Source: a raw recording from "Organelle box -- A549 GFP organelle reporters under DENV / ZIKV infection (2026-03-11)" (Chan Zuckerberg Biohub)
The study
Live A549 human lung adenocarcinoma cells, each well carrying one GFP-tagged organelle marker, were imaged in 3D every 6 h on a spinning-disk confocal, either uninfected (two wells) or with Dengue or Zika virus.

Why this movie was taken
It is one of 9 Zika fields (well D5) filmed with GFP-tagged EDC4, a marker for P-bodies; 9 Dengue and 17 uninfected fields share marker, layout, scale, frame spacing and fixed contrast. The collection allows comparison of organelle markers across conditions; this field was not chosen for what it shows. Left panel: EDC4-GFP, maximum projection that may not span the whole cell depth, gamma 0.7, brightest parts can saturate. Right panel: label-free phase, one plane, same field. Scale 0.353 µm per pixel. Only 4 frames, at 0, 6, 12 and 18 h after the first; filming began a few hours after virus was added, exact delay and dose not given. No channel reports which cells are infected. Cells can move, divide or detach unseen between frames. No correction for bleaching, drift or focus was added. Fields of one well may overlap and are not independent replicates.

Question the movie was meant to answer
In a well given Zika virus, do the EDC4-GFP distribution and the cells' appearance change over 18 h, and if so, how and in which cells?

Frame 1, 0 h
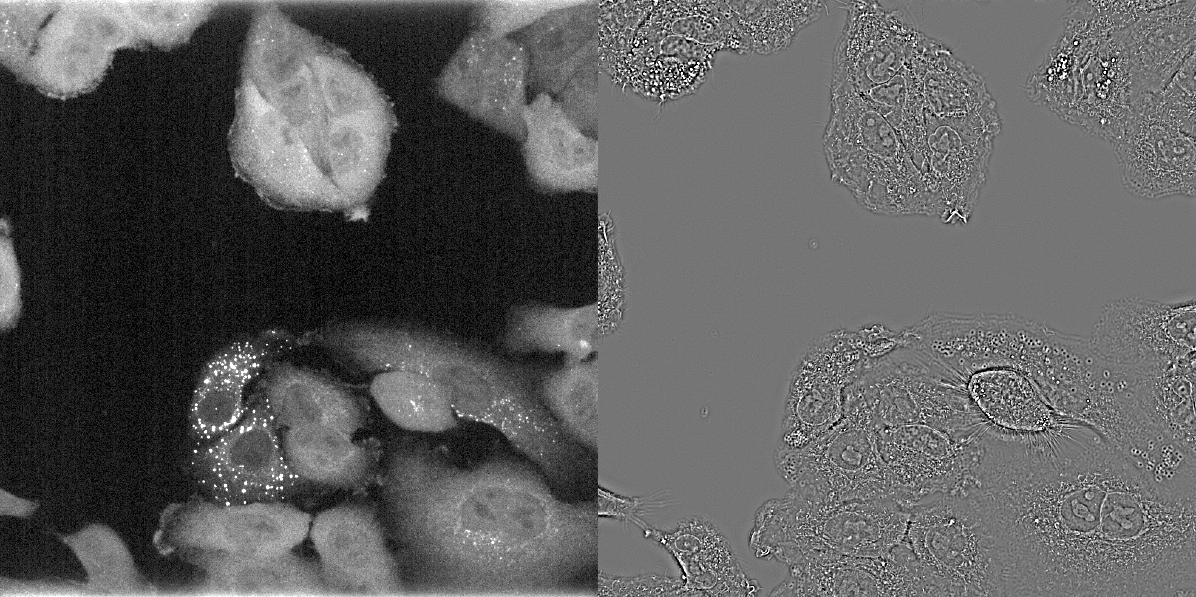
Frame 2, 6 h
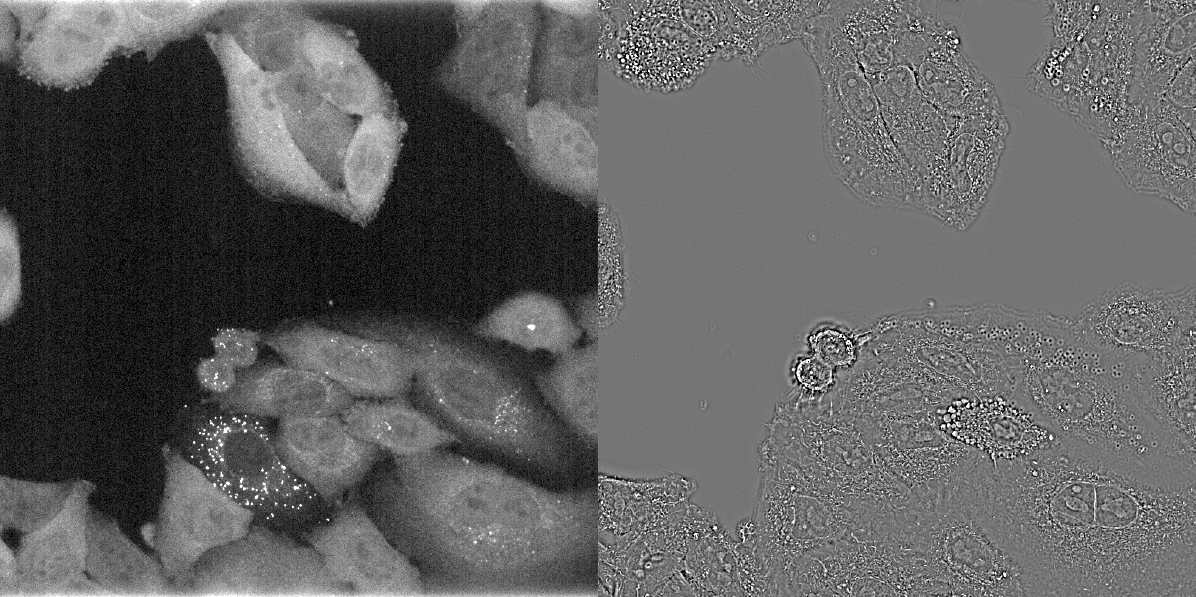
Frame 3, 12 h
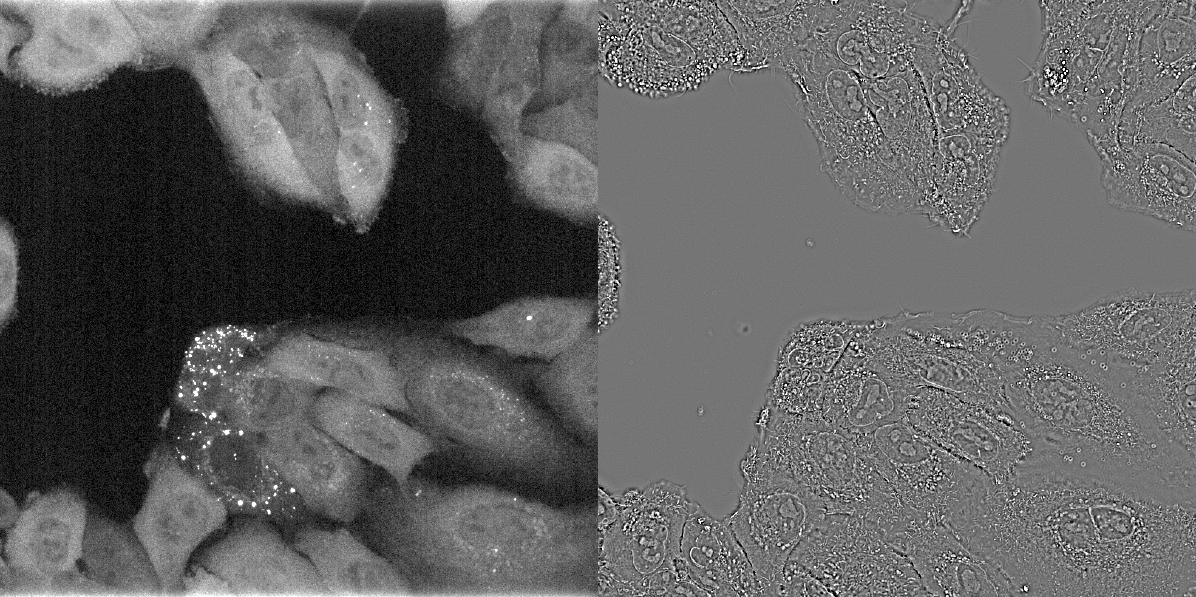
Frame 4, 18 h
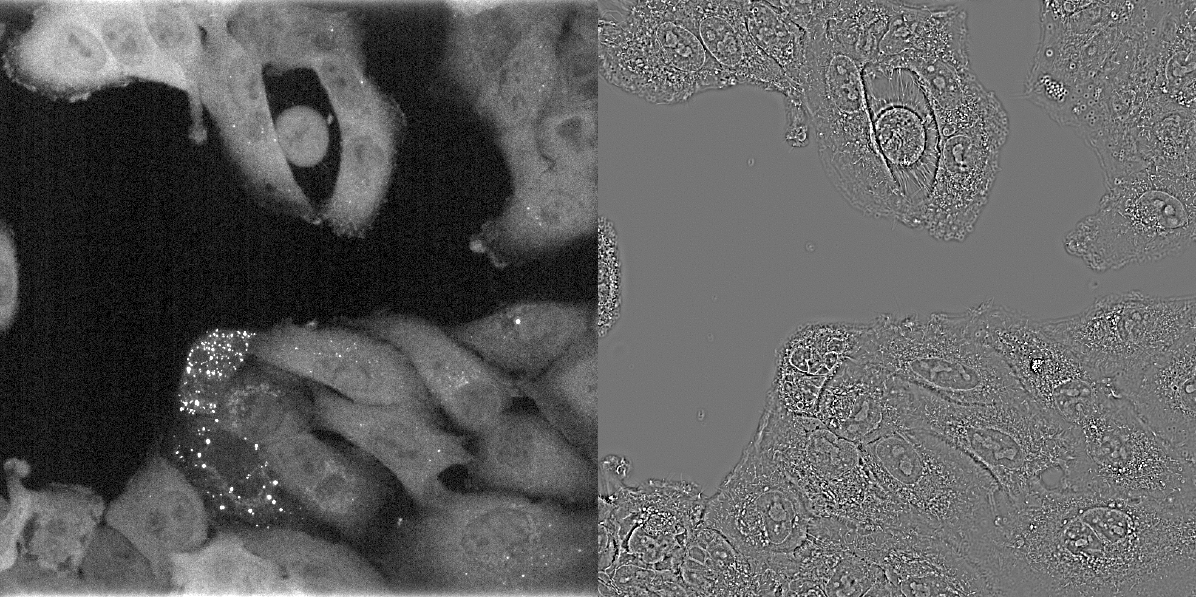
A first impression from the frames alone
Granule-rich cells combine many EDC4 granules with a lower diffuse signal than granule-poor cells, so a higher reporter level alone does not explain them. Seen: the two granule-rich cells at 0 h, and the daughters and lower neighbour later, hold dozens of bright granules in relatively dim cytoplasm. Upper-island cells have brighter diffuse EDC4-GFP but few, faint granules. Established: in simple one-component condensation, extra protein enters the granules while the dilute phase stays near a fixed threshold, so a cell brighter in the dilute phase should also condense. Inference: the cell classes probably differ in condensation threshold (client mRNA, DDX6/4E-T-type partners, EDC4 modification) or in what the GFP is attached to. This weakens the summary's suggestion that reporter level alone explains the state.

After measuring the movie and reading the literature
Granule-rich EDC4 cells are a dim, virus-independent minority
In four of six fields examined, two neighbouring cells packed the P-body marker into dozens of bright granules over a dim background, while the other cells glowed evenly through cytoplasm and nucleus; uninfected cells show the same split, so the virus is not needed for it, but what makes the two kinds of cell differ was not tested.

What decides the cause could not be tested here: no blot, stain, untagged control or unsaturated 3D data exist. The observation itself holds.

Eight granule-rich cells in four fields have dilute EDC4-GFP of 0.11-0.19 (linearised) with 6.6-11.1 bright spots per 100 µm²; eighteen diffuse cells, chosen to span brightness, have 0.15-0.74 with at most 1.7. In the Zika field the rich cells are at 0.15-0.18 and the bright upper-island cells at 0.51-0.57. A matched automatic measurement put the granule-rich patch below its neighbours in 16 of 16 frames from those four fields, repeats rather than independent cases. Neighbours share focus, bleaching and contrast. Projection could distort thickness, but three rounded rich cells (0.24-0.29) also stay below six rounded diffuse ones (0.39-0.69). Saturation makes granule and total signal lower bounds.

Two of the eighteen diffuse cells are as dim as rich cells and still lack many granules, so dimness does not produce granules either. The pattern is found in two of three uninfected fields, one of one Dengue and one of two Zika fields. Virus is therefore not required.

The first reader's narrow conclusion, that higher diffuse reporter level does not explain granules, is supported. That a higher total level is ruled out is not: matching the median diffuse cell would need saturated pixels to average 3.8-8.3 times display maximum, which is possible. The fixed-threshold argument also assumes one molecule and one component; multicomponent condensates need not clamp their dilute phase (PMC8289413).

The nuclei hint that the molecules differ. Fourteen of fifteen diffuse nuclei are at about cytoplasmic level and fifteen of fifteen show GFP excluded from nucleoli, which a large cytoplasmic fusion would not be expected to do. Eight of ten rich measurements show a darker nucleus. Against this, two rich ratios lie in the diffuse range, seven of nine rich nuclei show weak exclusion too, and GFP-EDC4 has been seen in nuclei of some U2OS cells (PMC5840268).

I favour a mixed reporter line, about 50%, as inference; false-positive cells in reporter pools are a known problem (PMC12346671). A real difference in condensation gets about 25%: the nearest known result is loss of GFP-EDC4 dots after LSM14A depletion (PMC9987799). Overexpression in the minority gets about 18%. What remains new is only the coexistence of both states in this untreated line. The practical message is to separate the classes before scoring infection effects on P-bodies.

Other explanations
1. Same fusion, different condensation capacity (client mRNA, LSM14A/DDX6 partners, EDC4 modification), the first reader's reading: about 25%. For: GFP-EDC4 fails to form dots when LSM14A is depleted; weak nucleolar exclusion in rich nuclei too. Against: does not by itself explain near-equal nuclear signal. Needs DDX6/LSM14A/EDC4 stains: not run.
2. Rich cells overexpress the fusion; the majority has little fusion over unrelated fluorescence: about 18%. For: 22-52 detected spots in the eight 0 h cells (56 in one at 6 h) against 4-7 P-bodies per U2OS cell. Against: rounded rich cells mean 0.26-0.34 v 0.39-0.69 in rounded diffuse (3 v 6). Interphase totals cannot exclude it: equality with the median diffuse cell needs saturated pixels to average 3.8-8.3 times display maximum, which is possible for granules.
3. Projection, thickness, masking: <5% (16 of 16 frames; rounded cells).
4. Autofluorescence alone gives the diffuse signal: about 5%; rich nuclei (0.11-0.22) are a low ceiling, but there is no untagged control and one dim diffuse nucleus (0.14) is inside it.
5. Virus-induced granules: <2%; 4 of the 8 frame-1 rich cells are in uninfected wells.

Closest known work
Nearest: PMC9987799 (opened, passages): GFP-EDC4 forms cytoplasmic dots and fails to after LSM14A depletion. Same: dotted and dot-free states of GFP-EDC4. Differs: imposed by depletion in transfected cells. Left as new: only that both states coexist untreated in this A549 line, perhaps for a technical reason.
PMC3534667 (opened, passages): P-bodies disperse in mitosis, no memory of their number. Same: rounded rich cells have fewer granules and brighter cytoplasm. Differs: here the class, not the number, appears kept.
PMC8289413 (opened, passages): dilute phase not clamped in multicomponent condensates. Same: bears directly on the fixed-threshold argument. Differs: theory, not EDC4.
PMC5840268 (opened, passages): EDC4 partly nuclear by fractionation and GFP imaging; counts against 'nuclear means free GFP'.
PMC12346671 (opened, passages): false-positive cells from random integration in reporter pools; different gene and cells.
PMC11037917 (opened, passages): lentiviral split-tag parents express heterogeneously.
PMC10964699 (abstract only, not opened): unwanted random integration in transgene editing.

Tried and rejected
Against or uninformative: tile-wise dilute v spots, Spearman only -0.07, since most dim tiles hold no granules; a numerical nucleolus/nucleoplasm ratio (p5/p75) did not separate classes, rich 0.55-0.77 v diffuse 0.67-0.86, replaced by the phase correlation, where 7 of 9 rich nuclei were also negative; 2 of 10 rich nuclear ratios in the diffuse range; 2 of 18 diffuse cells as dim as rich ones. First nucleus/cytoplasm discs partly misplaced, P values not used. A check used different statistics on the two sides; redone in a check. Interphase total GFP undecidable because of saturation. Virus as cause rejected. Not possible: 3D phase plot, stains, blot. Not done: formal lineage tracking at 6 h spacing.

